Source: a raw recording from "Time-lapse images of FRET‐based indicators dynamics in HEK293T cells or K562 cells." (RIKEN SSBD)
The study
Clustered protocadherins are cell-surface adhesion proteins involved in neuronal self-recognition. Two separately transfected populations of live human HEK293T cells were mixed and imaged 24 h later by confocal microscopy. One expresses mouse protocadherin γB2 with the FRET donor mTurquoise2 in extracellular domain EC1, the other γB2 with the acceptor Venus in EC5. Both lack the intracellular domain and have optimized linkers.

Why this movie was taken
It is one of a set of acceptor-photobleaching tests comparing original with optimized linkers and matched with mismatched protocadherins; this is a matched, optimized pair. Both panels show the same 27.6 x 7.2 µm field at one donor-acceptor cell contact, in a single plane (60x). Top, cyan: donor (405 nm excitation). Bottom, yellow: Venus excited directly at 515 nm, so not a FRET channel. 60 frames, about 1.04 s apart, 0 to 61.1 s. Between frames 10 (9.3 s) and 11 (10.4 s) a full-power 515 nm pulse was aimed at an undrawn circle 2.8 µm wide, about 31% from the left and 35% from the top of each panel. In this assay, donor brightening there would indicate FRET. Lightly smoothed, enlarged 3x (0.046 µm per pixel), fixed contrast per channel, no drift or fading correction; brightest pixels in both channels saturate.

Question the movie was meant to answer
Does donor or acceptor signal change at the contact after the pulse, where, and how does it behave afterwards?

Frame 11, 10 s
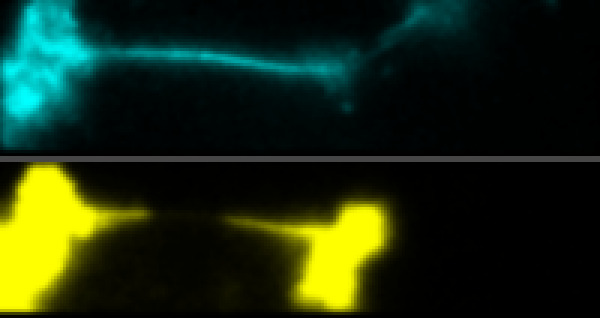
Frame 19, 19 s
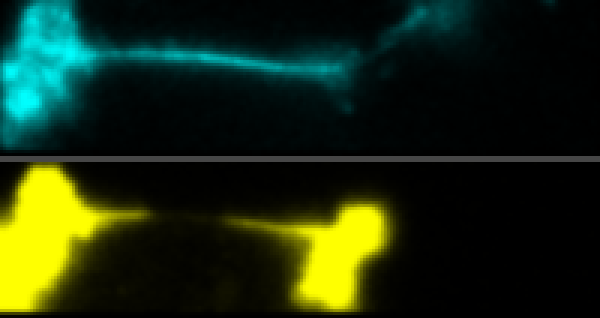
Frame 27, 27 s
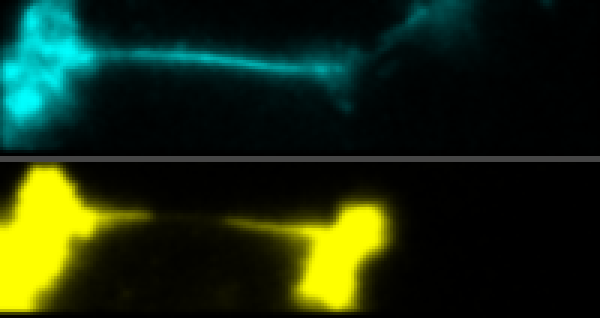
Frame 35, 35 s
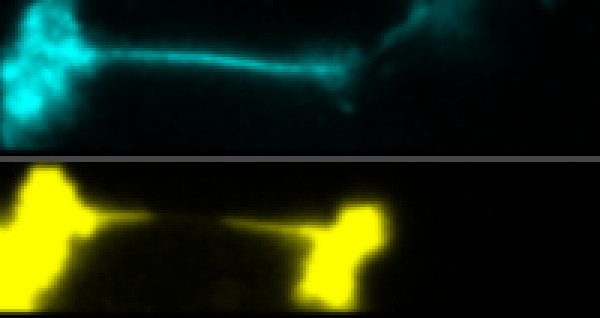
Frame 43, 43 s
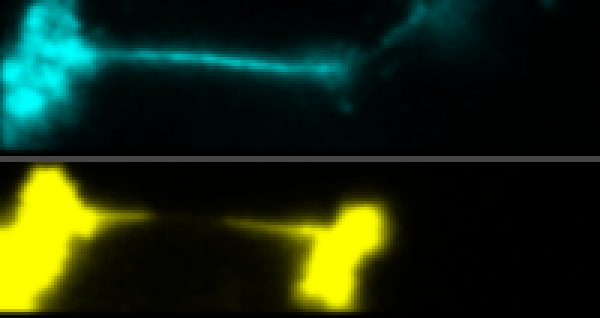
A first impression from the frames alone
Acceptor-side γB2 is nearly immobile at the contact although it lacks its intracellular domain. Frames: the Venus gap opens at frame 11 and stays dark to the end, its edges in place and, by the notes' estimate, widening by no more than about 0.1 µm. Knowledge: freely diffusing membrane proteins would blur such edges within seconds, and single γB2 trans bonds are weak. Inference: many-neighbour trapping in a cis-trans lattice is the likeliest hold, possibly helped by the truncation or by crowding in the cleft. The background does not predict this near-static behaviour, because the movie was taken to test FRET.

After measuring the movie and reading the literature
Truncated protocadherin barely moves, even at mismatched contacts
A shortened cell-adhesion protein bleached at a cell contact was hardly replaced within a minute, but it was just as static at two contacts with a non-matching partner, so these movies do not show that cell-to-cell binding is what holds it in place.

Protocadherin gammaB2 without its intracellular tail might be expected to slide in the membrane. The bleach pulse in this FRET test doubles as an unplanned FRAP experiment, and the first reader noticed that the Venus gap never refilled.

What cannot be tested comes first. The dataset has no binding-dead mutant, no full-length protein, no unrelated membrane protein and no gentler bleach. The cause of the immobility is therefore inference throughout.

The observation is correct. With scan fading cancelled, the gap holds 10% of the flank signal just after the pulse and 13% fifty seconds later. The edges widen by less than 0.1 um, and whole-profile fits give D of 0.001 um2/s (0.001-0.0015). The edge fit recovers simulated diffusion of 0.001-0.01. A cadherin moving at 0.12 um2/s, as reported for LI-cadherin at HEK293 contacts (PMC3478510), would have refilled the gap to about 95%. Saturation, drift and repeated frames are excluded on the line, and identical smoothing of all frames cannot keep a gap dark.

The explanation offered was trapping in a cis-trans lattice. The mismatched pairs test the need for matched binding. Donor unquenching was 19-28% in three matched movies and 2-4% in three mismatched ones. Yet D at the contact was 0.0005-0.0015 in 3 of 3 matched and 0.0005-0.001 in 2 of 2 fitted mismatched contacts; a third mismatched contact also stayed dark. The near-immobility thus does not track matched binding across the contact.

Three results limit this. Two mismatched movies have a small donor rise (3.8%), above their own noise, though the paper reports no FRET. Only one membrane segment is truly donor-free, and its D is 0.002, about four times that of the contact on the same cell; contact may therefore add some slowing, but that contact is mismatched, so matched bonds are not the reason. An unlabelled cell or the dish might touch that segment. Finally, the small early rise could be a few per cent mobile protein, haze or reversible YFP darkening (PMC4169462).

Remaining causes are same-cell assembly, crowding or corralling, substrate anchorage and light-induced cross-linking; the movies cannot choose. A lattice may still contribute where partners match.

The nearest paper is the source, PMC8593154, whose Fig. 2d caption describes a Venus time course, but whose text does not discuss mobility. Truncated gammaB4 forms ordered zigzags at HEK293 contacts (PMC11830823), while tailless E-cadherin recovers fast (PMC4728362). What remains new is a mobility estimate for tailless gammaB2 and its similarity at matched and mismatched contacts: a new case of a known kind, of modest interest.

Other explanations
1. Cis-trans lattice trapping (first reader), about 20% as main cause. For: gammaB4-deltaIC forms ordered zigzags at HEK293 contacts (PMC11830823); the one donor-free edge is somewhat faster than its contact. Against: 2 of 2 fitted mismatched contacts are as static as 3 of 3 matched ones. 
2. Photo-crosslinking or damage by the full-power pulse, about 15-20%. Not testable here: every movie uses the same pulse. 
3. Nonspecific corralling, crowding or substrate anchorage, about 25%. Would act at all contacts and edges, as seen; PMC4728362 reports non-adhesive trapping of about one third of E-cadherin, but not such near-total arrest. 
4. Cold or rigid cells, about 5-10%. Temperature unknown; donor puncta move and a Venus bud leaves the contact. 
5. Mismatched lines actually held by Venus-Venus homophilic contact with an unseen cell, about 10%. In other8 the tested line carries donor and is dimmer than the junction lines, which argues against. 
6. Starved reservoir, about 5%: main flanks lead to bright pools. 
7. Display, drift, saturation, smoothing or fading artefact, <3%. The movie was lightly smoothed (0.8 raw px, 0.11 um) identically in all frames: it adds a constant to edge width but cannot hide widening or keep a gap dark. My line averaging (5 px across; 9 px on the free edges) mixes in interior haze, which biases towards apparent refilling, not against it.

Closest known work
Nearest: PMC8593154 (opened, read in part): same constructs and experiment, Venus time course plotted according to the caption, mobility not discussed. Left as new: a number for the mobility, and its similarity at matched and mismatched contacts. 
PMC11830823 (opened, passages): gammaB4 lacking the ICD makes an ordered zigzag at HEK293 contacts, full length does not; static EM, other isoform; no FRAP in the passages searched. 
PMC3478510 (opened, passages): LI-cadherin in HEK293 moves at D=0.12 at contacts and 0.42 um2/s outside, about 100 times faster; it cites up to 90% immobile E-cadherin, or about 0.0007 um2/s, in plaques. 
PMC4728362 (opened, passages): E-cadherin lacking its tail recovers fast; about one third stays immobile without adhesion. 
PMC8901172 (opened, passages): zipper model; mismatches end chains. 
PMC4169462 (opened, passages): photoswitching can mimic partial recovery.

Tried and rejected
Rejected: my first claim of two partner-free segments. Only the other6 edge is donor-free; the other5 edge is not. Also withdrawn: 'no donor step' in mismatched pairs, since two of three have a small one. Erf fits on these edges were noisier (0.0016 and 0.0025); the other8 stub (17 px) was too short and was discarded. Interior haze as a mobile-pool control recovered only partly (main 0.40->0.57, other6 0.51->0.60, other4 0.45->0.51 of unbleached interior), so there is no strong natural positive control; simulated diffusion takes its place. Other edge fits that went against a single static value: other4 right edge widened 0.39->0.51 um (D 0.00105+-0.00013), other left edges -0.0002. other2 edges shift 0.2 um together, which is drift. Six searches gave no clustered-protocadherin FRAP paper.

